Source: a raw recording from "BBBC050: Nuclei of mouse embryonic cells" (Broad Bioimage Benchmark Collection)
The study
The collection holds 3D fluorescence time-lapses of 15 live early mouse embryos, imaged from the fertilized egg towards the blastocyst and published as a benchmark for nucleus segmentation. Eleven embryos carry H2B-mRFP1 (IX71 microscope) and four H2B-mCherry (CV1000); "train" and "test" name these two sets, not treatments.

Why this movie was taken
It is one embryo of the H2B-mRFP1 set, with no recorded treatment or stimulus. Single panel. Grey is histone H2B-mRFP1, marking chromatin, including that of any polar bodies; cell outlines are not labelled. 20x oil lens; each frame is a maximum projection of 51 planes 1.75 µm apart, so nuclei at different depths can overlap. Field 102 x 103 µm, 0.2 µm per pixel (0.8 µm raw, enlarged 4x). 11 frames, 8 h 20 min apart, 0 to 83 h 20 min after imaging began (times inferred from file names and the 10 min acquisition interval); time since fertilization is unknown. Only every 50th time point is archived, so divisions and movements can fall between frames and single nuclei cannot be tracked reliably. Light smoothing, fixed contrast, gamma 0.55; no registration or bleaching correction.

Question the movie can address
How do the number, size, shape, brightness and arrangement of labelled nuclei compare from frame to frame?

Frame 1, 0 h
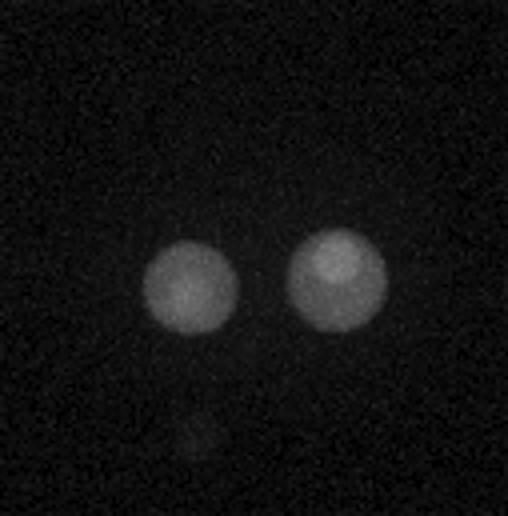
The mouse embryo spends its first days dividing without growing, so each cleavage partitions the egg's cytoplasm into smaller blastomeres. In normal development, male and female pronuclei form separately, replicate their DNA and meet at the first mitosis; compaction, lineage choice and blastocyst formation follow several divisions later. H2B-mRFP1 is incorporated into nucleosomes, so it reports chromatin but not cell borders. With no treatment applied, the series compares nuclear number, size and arrangement as cleavage proceeds.

The embryo is at its earliest stage, with two large interphase nuclei, each roughly 18–20 µm across and about 29 µm apart between centres. Their smooth, round outlines and diffuse histone signal show decondensed chromatin, with no mitotic chromosomes. Because imaging starts from the fertilized egg, they are probably the two pronuclei of a zygote, not yet in contact; without cell outlines, a two-cell embryo is not excluded, and the slight size difference cannot settle parental origin. The larger pronucleus holds a filled disc about 10 µm wide, nearly twice as bright as its surroundings. Three other embryos of this set show the same disc, also in the larger pronucleus, so a polar body overlapping by chance is unlikely. It is probably the single large nucleolus precursor body that mouse pronuclei form by fusion (PMC6101414), holding or coated with labelled histone; overexpressed H2B can enter nucleoli in other cells (PMC6165600), though no nucleolar marker confirms this here. The faint patch well away from both nuclei is probably a polar body with little labelled or degrading chromatin.

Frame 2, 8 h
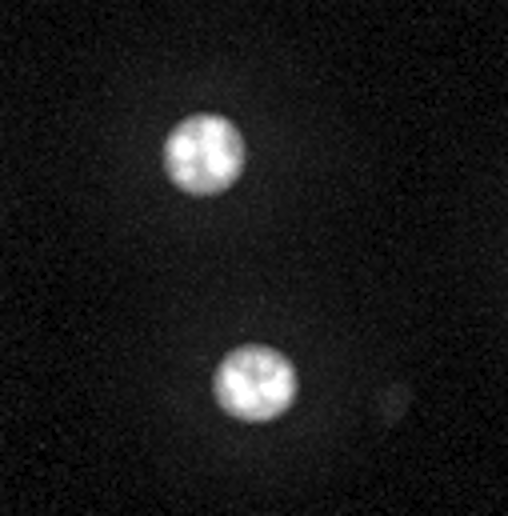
The embryo has probably completed its first cleavage, so the two nuclei now belong to sister blastomeres and are no longer pronuclei. The count is still two, but the centres lie about 47 µm apart instead of 29 µm, and each nucleus is smaller, roughly 14–15.5 µm across. Pronuclei normally draw together before mitosis, so this wider spacing supports the zygote reading at 0 h. The mitosis itself fell between frames, but three other embryos of this set appear to be in their first mitosis at about this time, so these nuclei have probably formed only recently.

Chromatin has also changed: its H2B-mRFP1 signal is far stronger and gathered into several large clumps within smooth, round interphase outlines. The brightness probably reflects continued production, maturation and nucleosomal incorporation of the reporter, with packing into a smaller volume adding to it. The clumps probably mark chromatin not yet fully decondensed after mitosis, or compact chromatin around nucleolar precursor bodies, although projection overlaps depths and the brightest areas saturate.

The compact disc in the larger pronucleus is gone, as expected if it was a nucleolus precursor body taken apart at mitosis. A faint body about 7 µm wide, some 28 µm from the nearer nucleus's centre, is probably polar-body chromatin.

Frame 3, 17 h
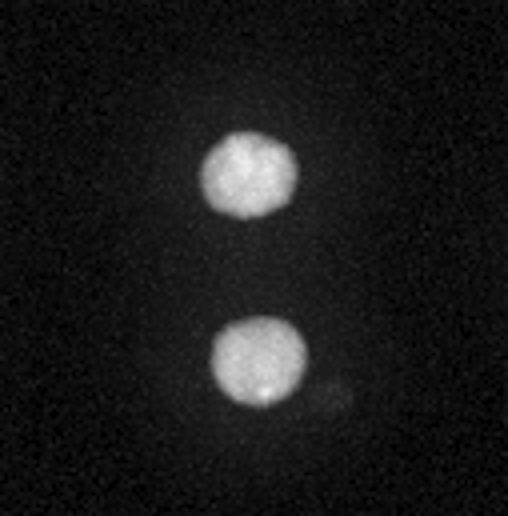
The embryo is still in interphase of the probable two-cell stage, and both blastomeres have enlarged their nuclei while loosening their chromatin. Each nucleus has grown from about 14–15.5 to 17–18 µm across, roughly 60–100% more volume if near-spherical, and the large H2B-mRFP1 clumps have given way to a finer, more even texture, apart from one compact focus near one nucleus's rim. Nuclear import and chromatin decompaction probably drive this. Brightness has dropped by only about a fifth, less than such swelling alone would dilute it, so total nuclear reporter has probably gone on rising, though saturation at 8 h and projection make this approximate.

Mouse two-cell blastomeres are known to have a long G2, during which the main wave of embryonic genome activation occurs; the unchanged count and swollen nuclei fit that stage, but H2B reports neither transcription nor cell-cycle phase. The nuclei now project about 37 µm apart instead of 47, and the faint presumed polar-body remnant lies nearer one of them, so the embryo has probably rotated or its nuclei have shifted within their cells.

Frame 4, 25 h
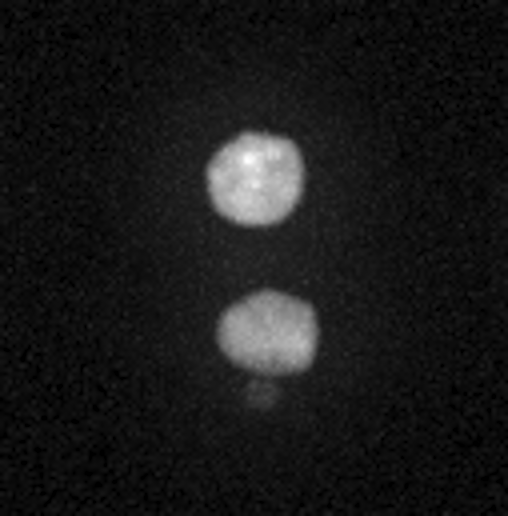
Both blastomeres remain in interphase, so the probable two-cell stage has now lasted at least 17 h from the 8 h frame. That length suits the long G2 known for this stage in mouse, when the embryonic genome takes over. The count is still two, and neither nucleus shows chromosomes condensed for mitosis.

The sisters now differ. One nucleus is round, about 19–20 µm across, with a few small bright H2B-mRFP1 foci, probably compact chromatin. The other is dimmer, smoother in texture and angular, about 20 by 17 µm, and its rim focus is no longer distinct. Its nuclear envelope may be deforming under cytoskeletal forces, but a change in orientation could also alter the outline. Greater depth could explain its dimness, so this does not show less histone or unequal cell-cycle progress.

The nuclei project about 31 µm apart instead of 37, and the faint presumed polar-body remnant has shifted around the dimmer nucleus, which again suggests embryo rotation or nuclear movement.

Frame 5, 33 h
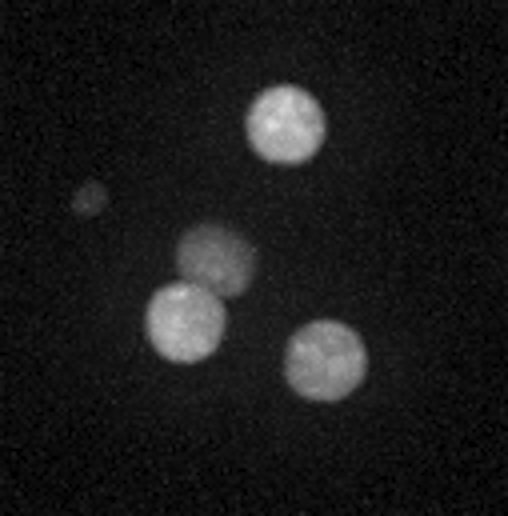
The embryo has completed its second round of cleavage and now has four interphase nuclei, presumably one in each blastomere of a four-cell embryo. Both sisters divided within this 8 h interval, so their differences at 25 h did not amount to a long delay between them, though the mitoses and their order were missed. This doubling supports the two-cell reading from 8 to 25 h.

Each daughter has reassembled a round nucleus about 15–16 µm across, roughly 60% of its parent's volume. Total nuclear volume has therefore risen by about a fifth to a quarter, if the nuclei are near-spherical. In other mouse embryos too, nuclei take up a growing share of cell volume as cleavage proceeds, and cytoplasm inherited at mitosis helps set the size of each new nucleus (PMC4913252). Decondensed H2B-mRFP1 signal with a few small foci shows that all four have left mitosis.

Two nuclei touch in projection, and the dimmer, blurred one probably lies at another depth, consistent with the often tetrahedral four-cell arrangement. The faint 7 µm body, now well clear of every nucleus, remains probably a surviving polar body.

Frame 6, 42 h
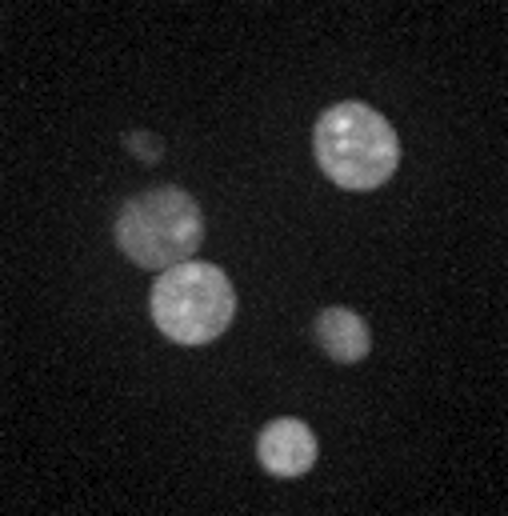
The embryo has begun its third cleavage asynchronously: one four-cell blastomere has divided while three have not, giving five nuclei, presumably in five cells. The newest pair are probably sisters, about 25 µm apart between centres. Both are smooth and already decondensed, so their mitosis fell between frames. At 11–12 µm across, each has only about a third of the volume of an undivided nucleus, less than the half seen after the previous cleavage. They have therefore probably left mitosis recently and are still swelling by nuclear import.

The other three nuclei have grown from about 16 to 17–18 µm, roughly 25–35% more volume if near-spherical, and carry more distinct H2B-mRFP1 foci. These foci are probably pericentromeric heterochromatin gathering into chromocentres, as known in mouse embryos of this age. The large nuclei could be in G2, but none shows condensed mitotic chromosomes.

Slight asynchrony is normal in mouse cleavage and need not indicate a fate difference. The faint probable polar body persists, now closer to the dimmer nucleus.

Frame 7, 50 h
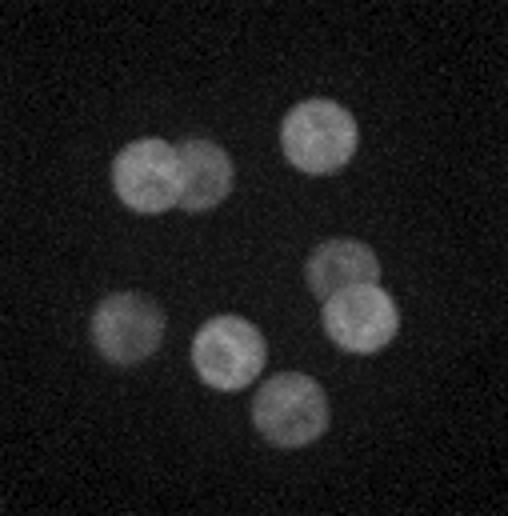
The embryo has completed its third cleavage: the three blastomeres that lagged at 42 h have now divided, giving eight nuclei, presumably one per cell of an eight-cell embryo. Their mitoses fell between frames. All eight are round, decondensed and about 14–15 µm across, so the small pair from 42 h has roughly doubled in nuclear volume. That supports recent mitotic exit followed by import-driven swelling, and the asynchrony leaves no lasting size difference.

Each nucleus holds about two-thirds of the volume of a full-grown four-cell nucleus, so this cleavage has raised total nuclear volume by roughly a third. That again fits the growing nuclear share of cell volume known in mouse cleavage (PMC4913252). The bright H2B-mRFP1 foci have faded into a finer texture, probably because chromatin was reorganized after mitosis; weaker signal from histone dilution or bleaching could contribute.

The nuclei surround a nucleus-free centre, as expected before inner cells form. Mouse embryos normally compact at this stage, but nuclei alone cannot show it. The probable polar body is no longer visible; it may be hidden, faded or degraded.

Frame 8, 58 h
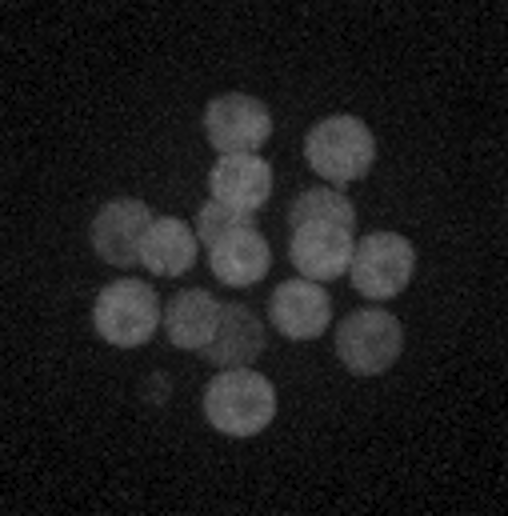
The embryo has completed its fourth cleavage: 16 round, decondensed nuclei can be counted where there were eight, so presumably all eight blastomeres have divided to make a 16-cell morula. The mitoses fell between frames. The nuclei span about the same area as before, as expected for cleavage without growth.

Nuclear sizes now differ. Several peripheral nuclei are about 13.5–14.5 µm across, whereas several more central ones are nearer 12 µm, roughly 60–70% of their volume. In mouse, divisions at this stage can place some daughters inside, and inner cells are often smaller, so this may reflect unequal cell volumes; later mitotic exit could also explain it. Central position in projection does not prove an inner cell, since surface nuclei above or below also appear there.

H2B-mRFP1 is dimmer despite the smaller nuclei, probably from reporter dilution or bleaching. The faint 7 µm body is visible again, so the probable polar body had not degraded at 50 h.

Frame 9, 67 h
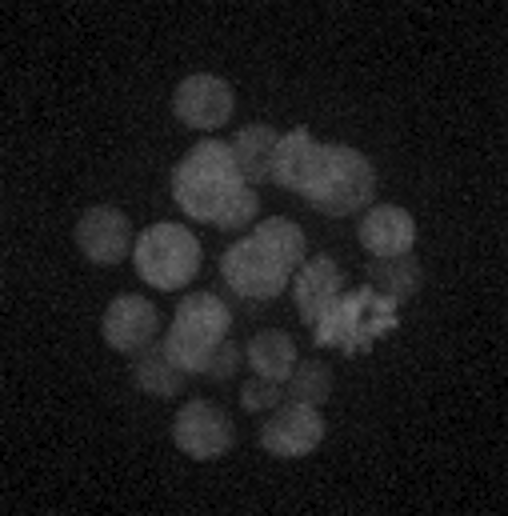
The embryo is partway through its fifth cleavage, moving from 16 towards 32 cells, and for the first time this series catches a mitosis. One cell has replaced its smooth nucleus with a brighter, jagged H2B-mRFP1 ring around a dark centre. This is probably a prometaphase or early metaphase chromosome rosette viewed along the spindle axis, with arms pointing outward; the dark centre would be chromosome-free spindle space. A second jagged nucleus near the edge may also be condensing, but overlap makes this uncertain.

Roughly 22–24 bodies are now distinguishable, so several cells have divided while others have not. Nuclei about 13–14 µm across may be undivided, whereas many of 10–12 µm are probably daughters. Asynchrony normally grows with successive cleavages.

The nuclei span about 70 by 77 µm instead of 65 by 69. This could mark early expansion, but rotation could contribute and no clear cavity is evident. A small body of 8–9 µm could be the polar body or a young nucleus.

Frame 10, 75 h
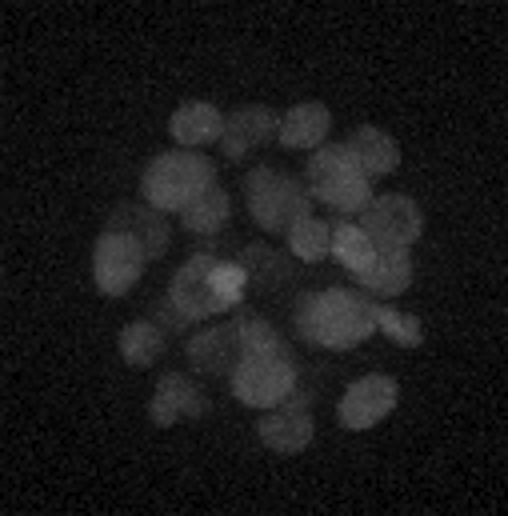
The embryo has probably moved through most of its fifth cleavage towards 32 cells, in the late morula to early blastocyst range. About 28–30 bodies can now be separated where 22–24 were, and overlap probably hides others. The 67 h chromosome rosette is gone, so that cell has presumably finished mitosis.

Chromatin is still condensed in two places: an irregular bright clump about 7 µm wide over a dimmer nucleus, and a rod about 9 by 5 µm near the edge. They could be mitotic chromosomes, the rod perhaps a plate seen side-on, but pyknosis in a dying cell or a polar body is also possible.

Several peripheral nuclei are now oval rather than round, perhaps because outer cells are flattening as trophectoderm forms; tilt or recent mitotic exit could look similar. The nuclei span about 67 by 71 µm, less than at 67 h, so the expansion suggested there is not supported. No clear cavity is evident. The dimmer H2B-mRFP1 fits continued dilution or bleaching.

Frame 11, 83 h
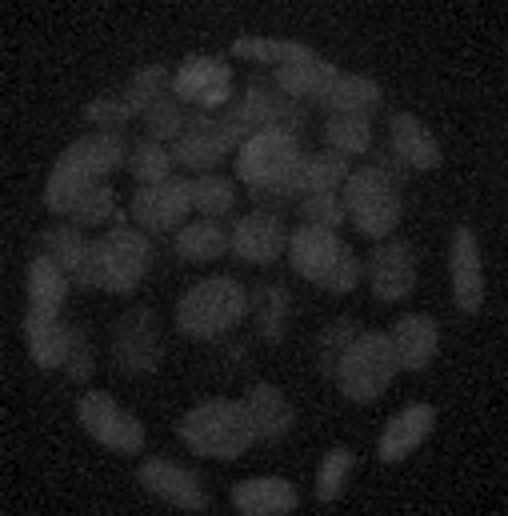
The embryo has become a blastocyst, with a fluid-filled cavity very probably opening during this interval. Its nuclei now span about 92 by at least 95 µm, reaching the field edge, instead of 67 by 71. If near-spherical, it encloses more than twice the earlier volume. Cleavage alone would not do this; in mouse, trophectoderm pumps sodium inward, water follows and tight junctions hold the fluid.

The nuclei support this layout. Around the rim many are flattened along the surface, some about 17 by 7 µm, as expected of stretched trophectoderm seen edge-on, which strengthens that reading of the ovals at 75 h. One half is sparsely populated, probably the cavity side; the other holds crowded, rounder nuclei about 10–11 µm across, probably inner cell mass overlapped by trophectoderm. H2B cannot confirm fate.

About 40–45 bodies are separable, so the sixth round has probably begun. The 75 h clumps are gone, favouring mitosis without excluding clearance of dying cells. One brighter, uneven nucleus near the rim may be condensing.

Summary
The early mouse embryo divides its cytoplasm among ever more cells without growing, then separates an outer epithelium from inner cells and pumps in fluid. This embryo began with two nuclei, probably a zygote's pronuclei, the larger holding a bright disc that was probably a nucleolus precursor body. By 8 h it was probably two-celled, and both nuclei stayed in interphase through 25 h, swelling to about 18–20 µm. The count was four by 33 h, five at 42 h, as blastomeres divided out of step, eight at 50 h and 16 at 58 h. Divisions then spread out: about 22–24 bodies were visible at 67 h, with one chromosome rosette in mitosis, and 28–30 at 75 h. By 83 h the embryo had 40–45 separable nuclei. It had widened from about 70 to over 90 µm, with flattened nuclei around its rim and one sparse half, as expected of a blastocyst. Trophectoderm fluid transport is the known cause of such expansion; the movie shows its result, not the pumping.

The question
The movie answers this partly. Number is clear from 0 to 58 h (2, 2, 2, 2, 4, 5, 8, 16), but overlap makes counts from 67 h minimum estimates. Size is clear: nuclei swell within interphase (8–25 h) and shrink across cleavages, from about 18–20 µm to about 10–11 µm for rounder nuclei at 83 h. Shape is mostly round until ovals appear at 75 h and flattened rim nuclei at 83 h. Arrangement changes from a few separated nuclei to a cluster, then a polarized shell. Brightness rises sharply by 8 h and later declines, but depth, bleaching and dilution confound it. Lineages, cell borders and most mitoses remain unseen.

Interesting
1. Summed nuclear volume rises nearly threefold from 25 h to 58 h, in steps across cleavages, while total embryo volume is known to stay constant from the 8-cell to the 32-cell stage (PMC6892278). A rising nuclear share of cell volume is known in mouse, where PKC activity rather than import rate has been implicated (PMC4913252). Each mitosis may therefore reset the nucleus to a larger share of its cell. Confidence is moderate, because projected diameters assume spheres. Segmenting the 3D stacks with a membrane label, with and without PKC inhibition, would test it.

2. At 58 h some central nuclei had 60–70% of the volume of peripheral ones. This could reflect the smaller inner cells known at this stage (PMC6892278) or later mitotic exit. Confidence is low to moderate. Tracking the original 10 min frames, then staining for CDX2 and SOX2, would separate position, timing and fate.

3. At 25 h one sister nucleus was angular and dimmer while the other was round. Cytoskeletal forces might deform its envelope shortly before division, though tilt and depth could mimic this. Confidence is low. Full-stack shape measurements across embryos, with lamin and actin reporters and brief actin or microtubule inhibition, would test it.

